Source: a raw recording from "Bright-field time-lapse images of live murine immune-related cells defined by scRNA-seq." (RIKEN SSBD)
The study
The depositors filmed single live mouse cells in bright field, then isolated each with an automated cell picker and assigned its type by single-cell RNA sequencing. One set covers three cell lines (T cell, leukemia, hematopoietic progenitor); the other covers primary blood CD4+ T, CD8+ T and B cells.

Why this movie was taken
It is one of many recordings that pair a cell's live appearance with its sequencing-defined type; it was not chosen for a particular event. This cell was typed as the leukemia line, and the three lines were imaged as a mixture (inferred from the file name). Greyscale transmitted light, one focal plane, Nikon Ti2-E inverted microscope, 20x objective; no fluorescent marker, and brightness depends on optical contrast and focus. 30 frames, 1 min apart, 0 to 29 min. The field is a 32 x 32 µm crop, enlarged 4x to 400 x 400 pixels (0.08 µm per pixel; originally 0.32), with one fixed contrast and no frames dropped or averaged. The crop appears to be re-centred on the cell in each frame (inferred), so travel across the dish cannot be read. No treatment or stimulus is recorded; medium, temperature and substrate are unknown.

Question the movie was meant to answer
What do the shape, outline and internal texture of a single cell of this type look like in bright field over about half an hour, and do they change?

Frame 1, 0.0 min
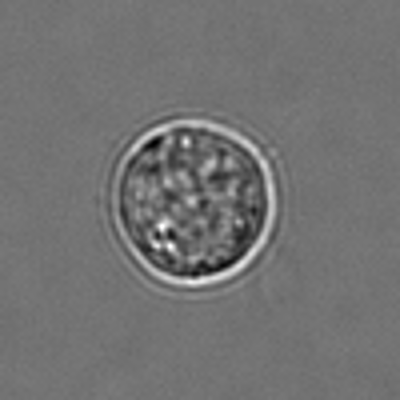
A single mouse leukemia cell rests here as a nearly perfect sphere about 13 µm across, the shape a suspended blood cell takes when cortical tension from actin and myosin under the plasma membrane balances internal pressure and nothing pulls it out. Leukemic blasts typically hold a large nucleus in a thin shell of cytoplasm packed with ribosomes, mitochondria and a few vesicles or lipid droplets, and lines of this kind usually grow without spreading on the substrate.

The cell appears intact: its outline is smooth and closed, with no blebs, lamellipodium or trailing uropod, so it shows no sign of polarising to crawl, dividing or dying. The interior is densely granular, and because contrast comes only from refractive index and focus, no nuclear border can be traced with confidence. A tight cluster of strongly refractile granules near one edge is probably lipid droplets or vesicles, and a lone bright granule sits beneath the cortex elsewhere.

With no stimulus recorded, the film tests resting behaviour: whether the cortex stays round or pushes out protrusions, and whether organelles rearrange from minute to minute. A single frame cannot show whether the cell is metabolically active; movement of those granules would be the first clue.

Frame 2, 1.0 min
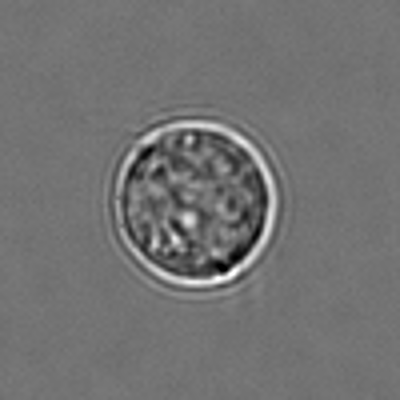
The leukemia cell reshuffles its contents within a minute while its cortex holds the same round form. The outline stays smooth and about 13 µm across, with no bleb or leading edge, so cortical tension still balances internal pressure. Faint short lines already stand just outside two opposite stretches of the cortex; they may be fine filopodia-like projections.

Inside, the refractile cluster has loosened into short streaks, and a larger bright body now lies about 2 µm closer to the cell centre. It may be a vesicle or droplet that moved inward or rose into focus; one-minute sampling cannot settle which. The lone granule under the cortex and the dark patch beside it barely shifted, which argues against the whole cell simply spinning in the image plane, though a slight tilt or focus change could contribute.

Opposite that dark patch, denser-looking material has gathered under the membrane, perhaps organelles pressed against the cortex. The rearrangement suggests a fluid cytoplasm, probably stirred by thermal jostling plus motor-driven transport, but movement alone does not prove metabolic activity, as my first note implied it might.

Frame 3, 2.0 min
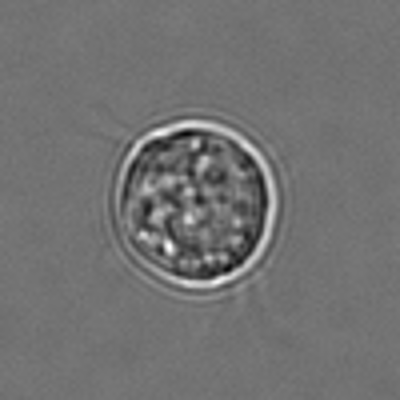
The leukemia cell's cortex now departs slightly from a circle: one side has flattened, and a shallow corner has formed a quarter-turn away, while the diameter stays near 13 µm. Uneven actomyosin tension could do this, although a small tilt of the cell could also alter its outline. No bleb or lamellipodium has formed, so the cell is not polarising to crawl.

Thin lines extend outward beside the corner, and equally distinct ones extend from the opposite side, where short lines already stood a minute ago. They reach several micrometres and run away from the surface, as fine filopodia-like projections partly out of focus would. The corner lying at the foot of one set fits a projection drawing on the membrane there, but this is a guess.

Inside, the lone granule under the cortex and the central bright body keep nearly the same places, though the body looks smaller, probably because it left the best focus. Around them, several small granules now line the cortex where the dense-looking material has thinned. My earlier reading of that material as organelles pressed against the membrane is therefore doubtful; local cortex curvature or focus could explain it.

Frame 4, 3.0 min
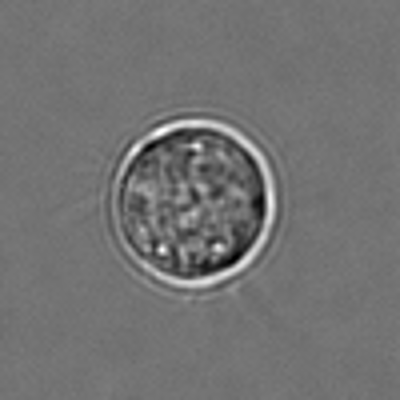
The leukemia cell relaxes back toward a circle: the side that had flattened bulges out again, only a faint corner remains on the neighbouring arc, and the diameter stays near 13 µm. Such quick recovery without a bleb or leading edge suggests a small fluctuation in cortical tension or a slight tilt, not the start of polarisation.

The thin lines outside the cell behave differently on its two sides. Those near the corner have gone, while a new set radiates about 40° farther round the same side. Those on the opposite side keep their place for a third minute. If they are filopodia or flexible tethers, some last for minutes while others sway, retract or leave focus within one.

Inside, two bright granules under the cortex nearly hold their places, which argues against a large rotation. The central body has faded into diffuse texture, and one brighter granule sits near where a pair of small ones lay; drift through focus explains this as well as fusion. The dark zone beneath the membrane has strengthened again, so it probably reflects focus or cortex curvature rather than a stable organelle layer.

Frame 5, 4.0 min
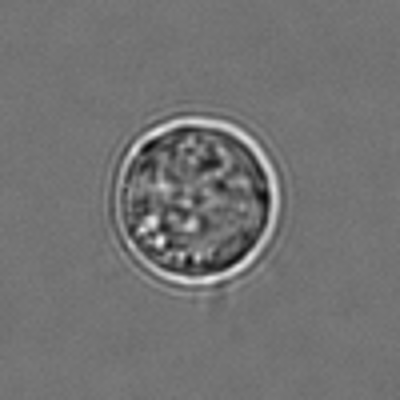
The leukemia cell reshuffles its granules again while its cortex stays closed, nearly round and about 13 µm across. Of the bright granules under the membrane, the one on the far side has dimmed and one of the opposite pair is no longer visible. Near the remaining one, three now form a tight cluster, with a row of smaller ones along the adjoining cortex. Vesicles or lipid droplets may have been jostled or carried there by motors, but rising into focus would look the same. A bright body also reappears near the cell centre, consistent with the earlier one returning to focus, though its identity is unproven.

The dark zones beneath the membrane hold their positions, but they may be set by cortex curvature, so they do not exclude a roll out of the image plane. The texture shows no turn of more than about 10° within the plane.

The thin lines outside have largely faded, leaving a faint smudge beside the cortex. Any projections therefore sway out of focus or shorten within a minute.

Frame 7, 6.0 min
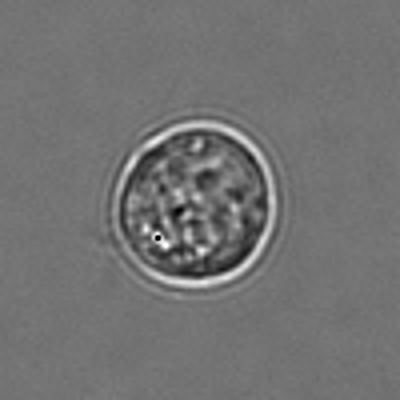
The leukemia cell's cortex now holds a small local deformation. A narrow kink formed on one side at 5 min and broadened by 6 min into a flattened, faintly indented arc, while the rest stays round and about 13 µm across. Locally stronger actomyosin contraction could draw the surface in, though a tilt is still possible. Nothing protrudes as a bleb or leading edge, so the cell shows no clear polarisation.

The refractile granules under the opposite cortex rearrange among themselves but stay in one neighbourhood, so they may be loosely confined by cytoskeleton or crowding. The tiny black point at the heart of one bright granule at 6 min is not a structure: it is a single original camera pixel, probably overflowed where the granule is brightest. It marks an unusually refractile granule, as a lipid droplet would be, and nothing more. The central bright body broke into several patches, through movement or defocus.

One dark zone under the membrane weakened, so my 4 min statement that these zones hold their positions no longer stands.

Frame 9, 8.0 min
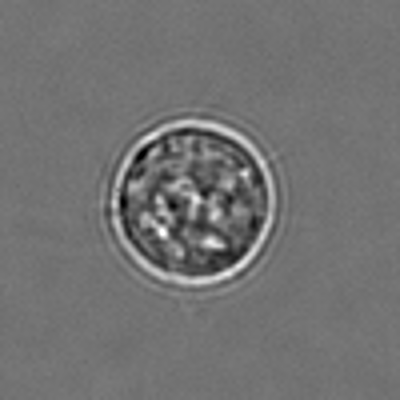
The leukemia cell's cortex largely releases its dent: the flattened, indented arc is deepest at 7 min, when the cell is about 7% longer than wide, and is nearly rounded out by 8 min. A local patch of actomyosin contraction that builds and relaxes over a few minutes would fit, though a roll of the cell could carry the dent out of view. Dark patches now lie beneath that arc, perhaps from changed membrane curvature or focus.

At 7 min two thin, nearly straight lines reach roughly 4 to 5 µm from opposite sides of the cell, then fade by 8 min, when a fainter line extends from another side. Their clarity strengthens the case for filopodia-like projections that sway through focus or retract, but not for crawling, since no leading edge forms.

Inside, two refractile groups stay in the same half of the cell while changing shape, supporting loose confinement, probably by cytoskeleton or crowding.

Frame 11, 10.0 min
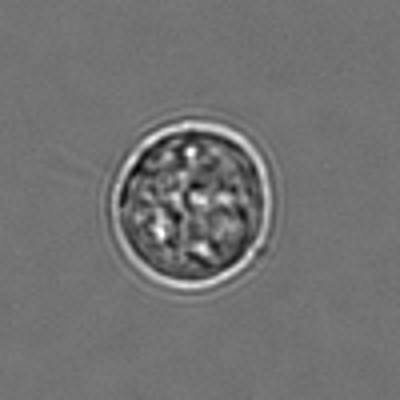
The leukemia cell's cortex deforms again after being nearly round at 8 min: two opposite sides are already flattening at 9 min, and at 10 min the cell is about 6% longer than wide. At 9 min a tiny notch marks the outline beside the foot of a thin line outside the cell, and at 10 min a small kink appears elsewhere, beside one refractile group, with a tiny dark spot just outside it. Patches of actomyosin pulling inward could do this, as could projections anchored at the cortex or a slight tilt. No bleb or leading edge forms.

The thin line on the notched side stays at nearly the same place from 9 to 10 min. This persistence suggests that some filopodia-like projections last at least a minute, although others flicker.

The two refractile groups blur into finer texture at 9 min, then sharpen near their 8 min places, so a focus or height change explains this better than dispersal and regrouping. Bright bodies also appear in the opposite half by 10 min, so refractile material is no longer confined to one side and the loose confinement I proposed is weaker.

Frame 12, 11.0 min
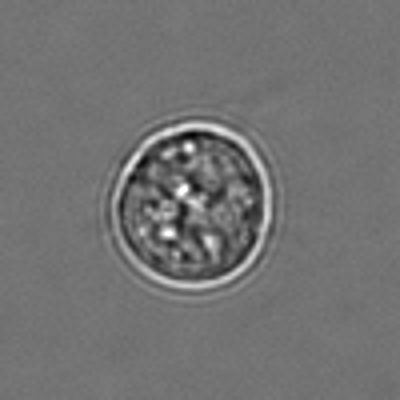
The leukemia cell's cortex smooths out the kink seen a minute ago, and the tiny dark spot just outside it disappears too, leaving a rounded arc there. A brief inward pull by actomyosin would fit, but losing both together fits equally well with a small projection that retracted or left the focal plane. The cell stays slightly oval, about 12.3 by 13 µm, with gentle flattening now on the opposite side, so its surface keeps fluctuating without a bleb or leading edge.

The thin lines that had lasted through 10 min are no longer visible, while a faint streak lies outside another part of the cell, so any projections still turn over or sway out of focus.

Inside, the granule under the cortex and the off-centre bright granule barely move, but the central bodies change: one bright spot now sits about 1.4 µm from the earlier brightest one, whose neighbour fades. It could have moved, or a dimmer granule nearby could have come into focus. Such mixed behaviour argues against simple in-plane rotation of the whole cell.

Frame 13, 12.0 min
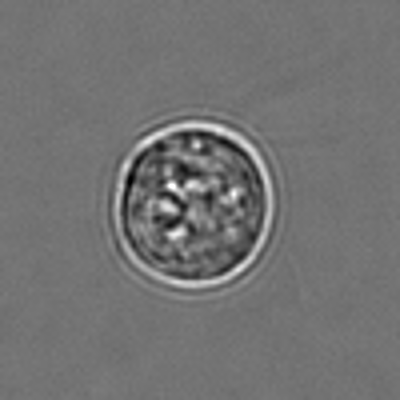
The leukemia cell's organelles rearrange more than its cortex does over this minute. In the middle of one half, a bright elongated body now lies inside a dark arc about 2 to 2.5 µm across, where a mottled patch lay at 11 min. This could be a large vesicle or a droplet group rising into focus; diffraction around a refractile body would also give a dark rim, so a new vacuole is not established.

If the two bright bodies flanking it are the same as before, they shifted by less than 1 µm in different directions, which fits independent jostling or transport better than in-plane rotation. A wedge-shaped bright patch elsewhere vanishes and granules near the opposite cortex brighten, so a roll or focus change could also contribute.

The cortex rounds out on one side but stays straight on the other, where a shallow corner ends the flat stretch. The cell stays slightly oval, with no bleb or leading edge. Outside, a thin line now runs several micrometres from nearly the same stretch of cortex as the streak seen at 11 min, with a second beside it, consistent with a filopodium that lasts from one minute to the next.

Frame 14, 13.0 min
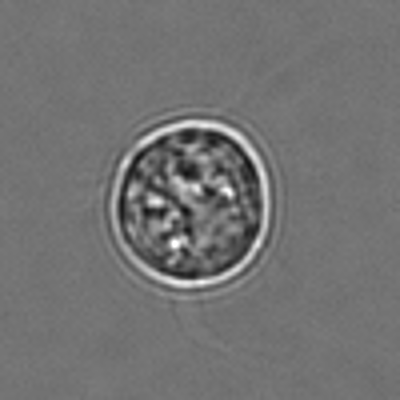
The leukemia cell's inner bodies keep shifting separately, and the rounded dark arc of a minute ago has opened into an oblique dark band. A stable large vesicle should have kept its rim, so the vesicle reading I offered at 12 min is now weaker; neighbouring refractile bodies passing through focus fit better. If the bodies are the same, the elongated one moved about 1 µm toward the cortex, while the one beside it moved less than 1 µm another way and looks more compact. The lone granule under the cortex is no longer visible, through movement or loss of focus.

Outside the cell, a thin curved line now runs roughly 6 to 7 µm from the cortex. Its bend suggests a flexible filopodium or tether rather than a stiff spike. A straighter line still leaves the stretch of cortex that bore one at 11 and 12 min, so the surface carries several at once, which a single loose thread would not explain.

The cortex flattens along one stretch and forms shallow corners, perhaps from uneven actomyosin tension or a tilt, but no bleb or leading edge appears.

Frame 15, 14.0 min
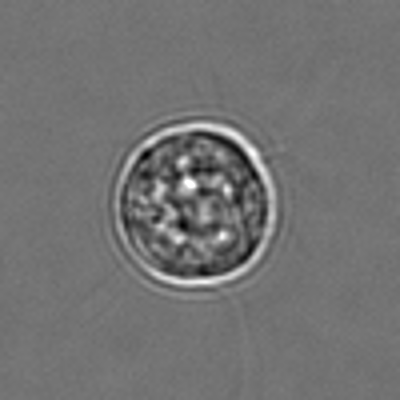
The leukemia cell still carries a long, flexible thread, but its course has swung within the minute. A curved line of similar length, roughly 7 µm, now meets the cell about 4 µm farther along the cortex and bends away at a different angle. One filopodium or tether swaying, or a second one coming into focus, would fit; a loose thread remains possible. In-plane rotation of the whole cell is unlikely to have carried it, because several inner bodies stay put.

A small kink has formed elsewhere in the cortex, with a short faint streak just outside it. This pairing resembles the one at 10 min and is consistent with a projection pulling on or rooted at the membrane, though focus could contribute. The rest is slightly rounder, about 12.9 by 13.2 µm, without a bleb or leading edge.

Inside, one near-central body brightens with little movement, while the elongated body fades to a patch and the dark band breaks up. New bright granules appear in two places, through transport or focus.

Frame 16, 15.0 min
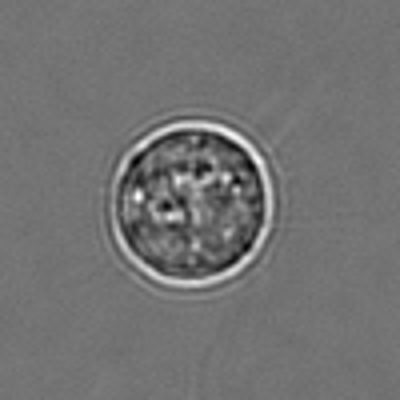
The leukemia cell relaxes its cortical kink within the minute, leaving only a slight corner and an outline of about 12.7 by 13.2 µm with no bleb or leading edge. The short streak outside the kink is gone too, so the two have again vanished together, as at 11 min. A projection briefly tugging the membrane remains plausible, but shared loss of focus does as well.

Inside, the brightest near-central body dims, a compact bright granule appears under a nearby stretch of cortex, and two dark spots partly edged by brightness emerge. These may be refractile droplets or vesicles at a new height; so many simultaneous changes suggest a slight roll or focus shift alongside real jostling. A dimmer granule in the opposite half stays within about 0.6 µm, so in-plane rotation alone does not explain them.

The curved thread has left its course, and a fainter trace nearby bends the other way. Faint lines also extend from two other places, consistent with several swaying filopodia but not proving them.

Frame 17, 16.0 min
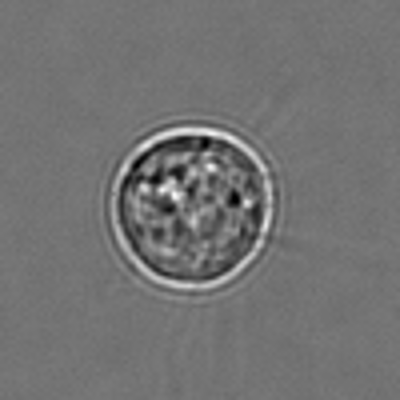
The leukemia cell rearranges its refractile bodies again while its cortex draws back toward a circle, about 12.8 by 12.9 µm. One side keeps a shallow corner and a flattened stretch, consistent with slightly uneven cortical tension, but there is no bleb or leading edge.

Inside, most refractile material now lies in the half opposite the one that held it in the first minutes: its centre of brightness has moved about 2 µm across the cell since 8 min, passing through the middle rather than round the rim. The texture shows no turn in the image plane, so the cell has probably rolled or its organelles have migrated past the nucleus. Bright granules gather beside a dark spot on one side. On the other, a larger dark spot beside a bright granule sits 1 to 1.5 µm from a similar pairing at 15 min; it may be the same droplet or vesicle moved, or another coming into focus.

Several faint, roughly parallel streaks now extend from one side, while another stays near its 15 min position. This fits multiple filopodia that sway or turn over separately.

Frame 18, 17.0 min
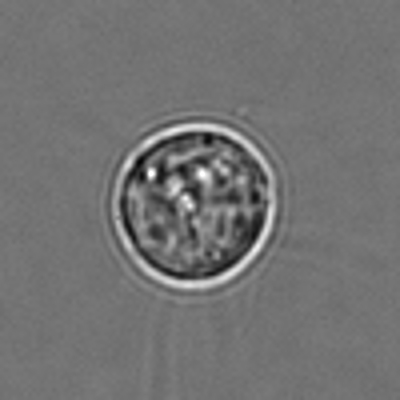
The leukemia cell moves some refractile bodies this minute while most of its interior holds its pattern, and the cortex stays nearly circular, about 13 µm across. The chain of granules near the dark spot has given way to separate bright bodies. If they are the same, one slid about 1 µm along the cortex and another about 1 µm toward the cell centre, which fits independent jostling or motor-driven transport better than rotation of the whole cell. Two other dark spots, one under the cortex and one deeper, barely shift, which also argues against a large roll.

The dark spot paired with a granule across the cell is replaced by a dark band, and a slender bright body about 3 to 4 µm long appears beneath the cortex. It could be a mitochondrion or a row of vesicles coming into focus.

One corner of the cortex sharpens slightly, without a bleb or leading edge. Faint streaks persist on the same two sides, but the parallel set has shifted and runs more than 7 µm, so swaying filopodia remain likely.

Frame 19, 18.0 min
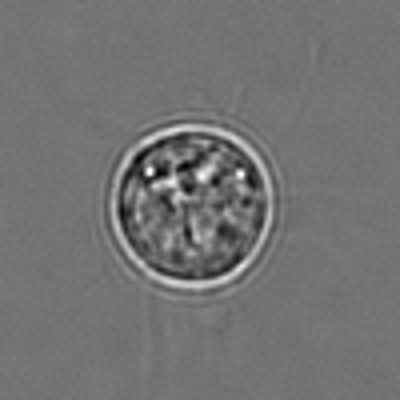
The leukemia cell's inner bodies change unevenly this minute while its cortex smooths the corner sharpened at 17 min, leaving a rounder outline about 13 µm across with no bleb or leading edge. Cortical tension evidently still evens out small irregularities quickly.

Two bright bodies in the same half keep their places within about 0.2 µm, while the near-central pair between them dims to a patch and a neighbouring body stretches into a short bar. Across the cell, a faint granule becomes sharply bright within about 0.5 µm of its earlier spot, so it more likely rose into focus than travelled or formed anew. Steady neighbours make a whole-cell roll or focus shift a poor sole explanation; independent vertical jostling of droplets or vesicles fits better.

The slender body is gone, replaced by a dark band, so a mitochondrion remains unproven. Outside, parallel streaks persist on one side, and a faint curved line about 6 µm long appears elsewhere without visible attachment, possibly a filopodium or loose thread.

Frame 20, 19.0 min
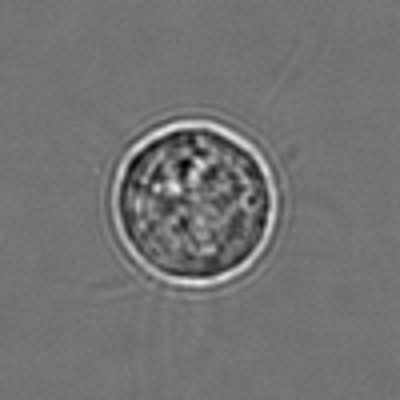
The leukemia cell's cortex flattens again along one stretch, leaving shallow corners at its ends, while the cell stays closed and about 13 µm across. Slightly uneven actomyosin tension or a small tilt would do this, and there is still no bleb or leading edge.

The interior turns by about 10° in the image plane, the only clear rotation so far. The turn carries the material of the granule-rich half but not the rest, and the threads outside do not follow, so the contents appear to slip beneath the cortex. The two ends of the short bar seen at 18 min now look like two separate bright spots, shifted as that turn predicts. The two sharpest granules, on opposite sides of that half, have no bright counterpart after it and probably left the focal plane, so my 18 min preference for purely independent jostling is weaker. On the far side, a dark spot stays within about 0.5 µm but gains a bright rim: probably a droplet or vesicle at a new height.

Outside, the parallel streaks persist, two fine lines now fan out nearby, and a straighter line about 5 µm long replaces the faint curved one, as several swaying filopodia would.

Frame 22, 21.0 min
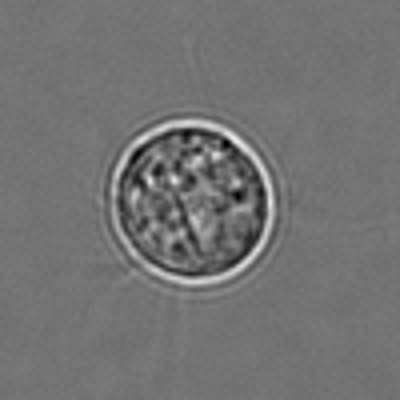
The leukemia cell shows a sharper internal boundary: dark, slightly curved lines at 20 min give way by 21 min to a nearly straight dark line about 5 µm long, with smoother material on one side and granules on the other. A shorter dark streak of similar tilt lay within about half a micrometre of this place at 18 min, so the feature probably comes and goes through focus rather than forming anew. It could be the edge or a fold of the nucleus, since blast nuclei are often indented, but an elongated organelle or an overlap of organelles would also fit.

Across the cell, the ringed dark point becomes an intense spot flanked by bright bands at 20 min, then loses much of that contrast. If it is one droplet or vesicle, it shifted just under 1 µm each minute, ending closer to the centre, while also changing height. A near-central bright body stays within about 0.6 µm, arguing against in-plane rotation.

The cortex rounds out its flattened stretch, then flattens mildly there again, with no bleb or leading edge. Outside, the parallel set thins to one long line that still leaves the same place as at 16 to 19 min, so a projection there has probably lasted about five minutes; a new pair stands beside it and a thin curved line shifts elsewhere.

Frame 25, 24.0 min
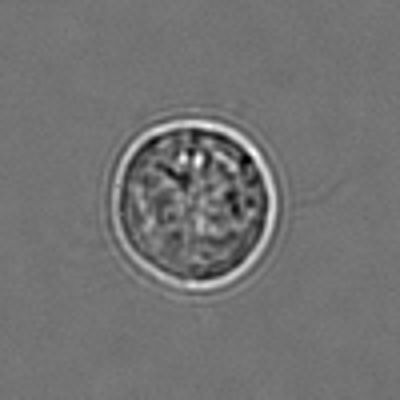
The leukemia cell loses the straight internal boundary within a minute: by 22 min only short dark fragments remain, and by 24 min a separate dark bar about 3 µm long lies near the bright granules. A nuclear edge or fold, suggested at 21 min, could have rolled out of focus, but shifting gaps or overlaps between organelles would fit as well.

Refractile granules crowd one cap under the cortex at 23 min, then give way to an intense pair and a nearby streak. Droplets or vesicles may be jostling there, though focus may choose which are seen. Across the cell, a dark spot wanders 1 to 1.5 µm per minute, if it is one body, then gives way to several spots in the same neighbourhood, consistent with loose confinement.

The cortex forms shallow corners at 23 min and largely smooths them by 24 min; the cell is again slightly oval, about 5% longer than wide. On one side, paired, nearly straight lines at 23 min give way to one wavy thread about 5 µm long that reaches the halo around the cell at the same place, as a flexible filopodium or tether rooted in the cortex would.

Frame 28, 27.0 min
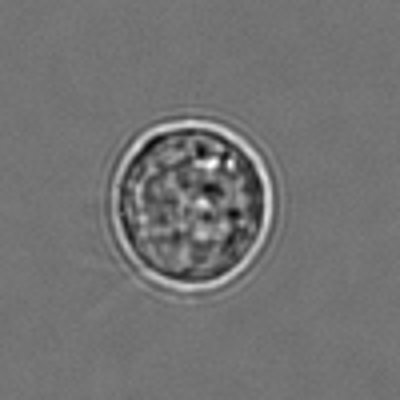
The leukemia cell keeps its refractile granules in the same region under the cortex while their arrangement changes. The intense pair separates from about 1.2 to 2.3 µm by 26 min, then one member fades. The pair seen at 27 min is therefore probably the other member plus a neighbour that has stayed within about 0.5 µm since 25 min. Jostling or transport fits the separation; focus could explain the fading.

In one half, a pale round body with a dark rim, about 2 µm across, appears at 25 min and becomes a patch in nearly the same place. It could be a vesicle or droplet changing height, though overlapping granules remain possible. Nearby dark spots sharpen, then mostly weaken. On the other side, a thin pale arc about 2 µm inside the cortex holds its place within about 0.2 µm from 25 to 27 min, steadier than anything around it. It could be part of the nuclear edge or a layer of organelles.

The cortex stays slightly oval, about 12 by 13 µm, with flattened stretches but no bleb or leading edge. Outside, the wavy thread leaves a shorter line and a dark spot at the same place at 25 min, gone by 26 min, as a retracting or tilting filopodium might; faint streaks show elsewhere.

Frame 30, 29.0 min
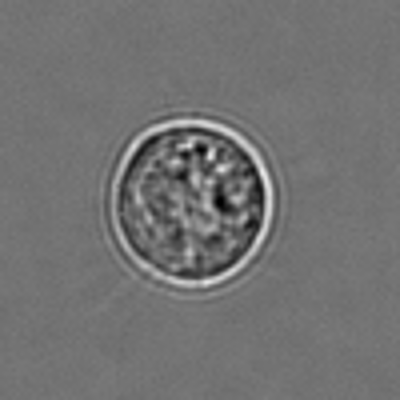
The leukemia cell ends the recording as it began, a closed, nearly round cell with no bleb, leading edge or cleavage furrow, while its contents keep rearranging, though more slowly than in the middle of the movie. The cortex stays slightly oval, about 12 by 13 µm, and its flattened stretches soften, so surface tension still limits irregularities to small, reversible ones.

Under one stretch of cortex, a dark spot holds within about 0.2 µm for two minutes while the bright granules around it dim and regroup, supporting loose confinement. Deeper in that half, two dark spots each shift 1 to 2 µm in a similar direction by 28 min, if they are the same bodies, then barely move by 29 min. The rest of the interior keeps its pattern through that step, and the pale arc inside the opposite cortex stays put, so local cytoplasmic drift is likelier than a roll of the whole cell; which organelles the spots are remains unknown.

A faint streak outside the cell lasts through all three minutes, consistent with a filopodium. Overall, the shape is stable and the texture is not, though focus changes prevent reading all of that change as transport.

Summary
A leukemia cell in suspension stays round because actin and myosin under its membrane balance internal pressure, while its organelles are stirred by thermal jostling and probably by motors, directly or as energy-dependent random motion [PMC10939199]. This cell kept a closed outline about 12 to 13 µm across from 0 to 29 min, never more than about 7% longer than wide. Its cortex made only small, reversible changes: a dent formed at 5 to 6 min, was deepest at 7 and rounded out by 8 min; kinks at 10 and 14 min relaxed within about a minute; and the cell was slightly oval at 6 to 7, 9 to 13 and 21 to 29 min. No bleb, leading edge or cleavage furrow formed.

Refractile bodies, probably lipid droplets or vesicles, rearranged every minute, and the internal pattern kept little resemblance to itself after about five. The cell did not spin in the image plane; only at 18 to 19 min did part of the interior turn, by about 10°. Most refractile material crossed from one half of the cell to the other between 8 and 16 min. Thin threads stood outside the cell through most of the movie, most numerous at about 16 to 21 min.

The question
The movie answers the question for this cell: a smooth, nearly round outline around a dense, granular interior with no reliably visible nucleus. The outline changes little, from round at 0 min to dented at 6 to 7 min, round at 18 min and slightly oval at 29 min. The texture changes strongly: compare the refractile cluster at 0 min, the separate bright bodies at 13 min, the paired sharp granules at 18 min and the straight dark line at 21 min. The black point at 6 min is a camera-pixel artefact, not part of the cell. The halo round the cell kept nearly constant brightness and width, so large focus drift of the whole cell is unlikely, but one plane per minute still cannot separate transport from rolling.

One cell cannot stand for the line. Of three other cells of this type filmed the same way, one stayed round and two repeatedly pushed out lobes, so a round, quiet outline is one of several forms and is not by itself diagnostic.

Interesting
First, the cell probably carries long, flexible filopodia or tethers. The threads point away from the cell on several sides, run up to its halo, and include one that left the same place from about 16 to 21 min. A round cell of the same line shows almost none, while a lobed one shows straight threads running from its surface. In a human AML line, filopodia-like structures became tunnelling nanotubes between cells in under three minutes [PMC5352373]; no contact with another cell is seen here. Confidence is moderate that they belong to the cell, low for their type. Membrane and F-actin labels with fast z-stacks would test this.

Second, small cortical kinks coincided with a thread, spot or streak just outside at 9, 10 and 14 min. Projections may briefly tug the membrane, but shared focus changes could do the same; confidence is low. Imaging every second with labelled actin and myosin, with and without myosin inhibition, would help.

Third, the refractile material crossed through the middle of the cell rather than round its rim. A roll out of the image plane, or migration of organelles past the nucleus, would do this. From 25 min a steady pale arc lay about 2 µm inside the opposite cortex, perhaps part of the nuclear edge. Confidence is high for the shift, low for its cause. Three-dimensional tracking of labelled nucleus, droplets and surface markers would separate these.

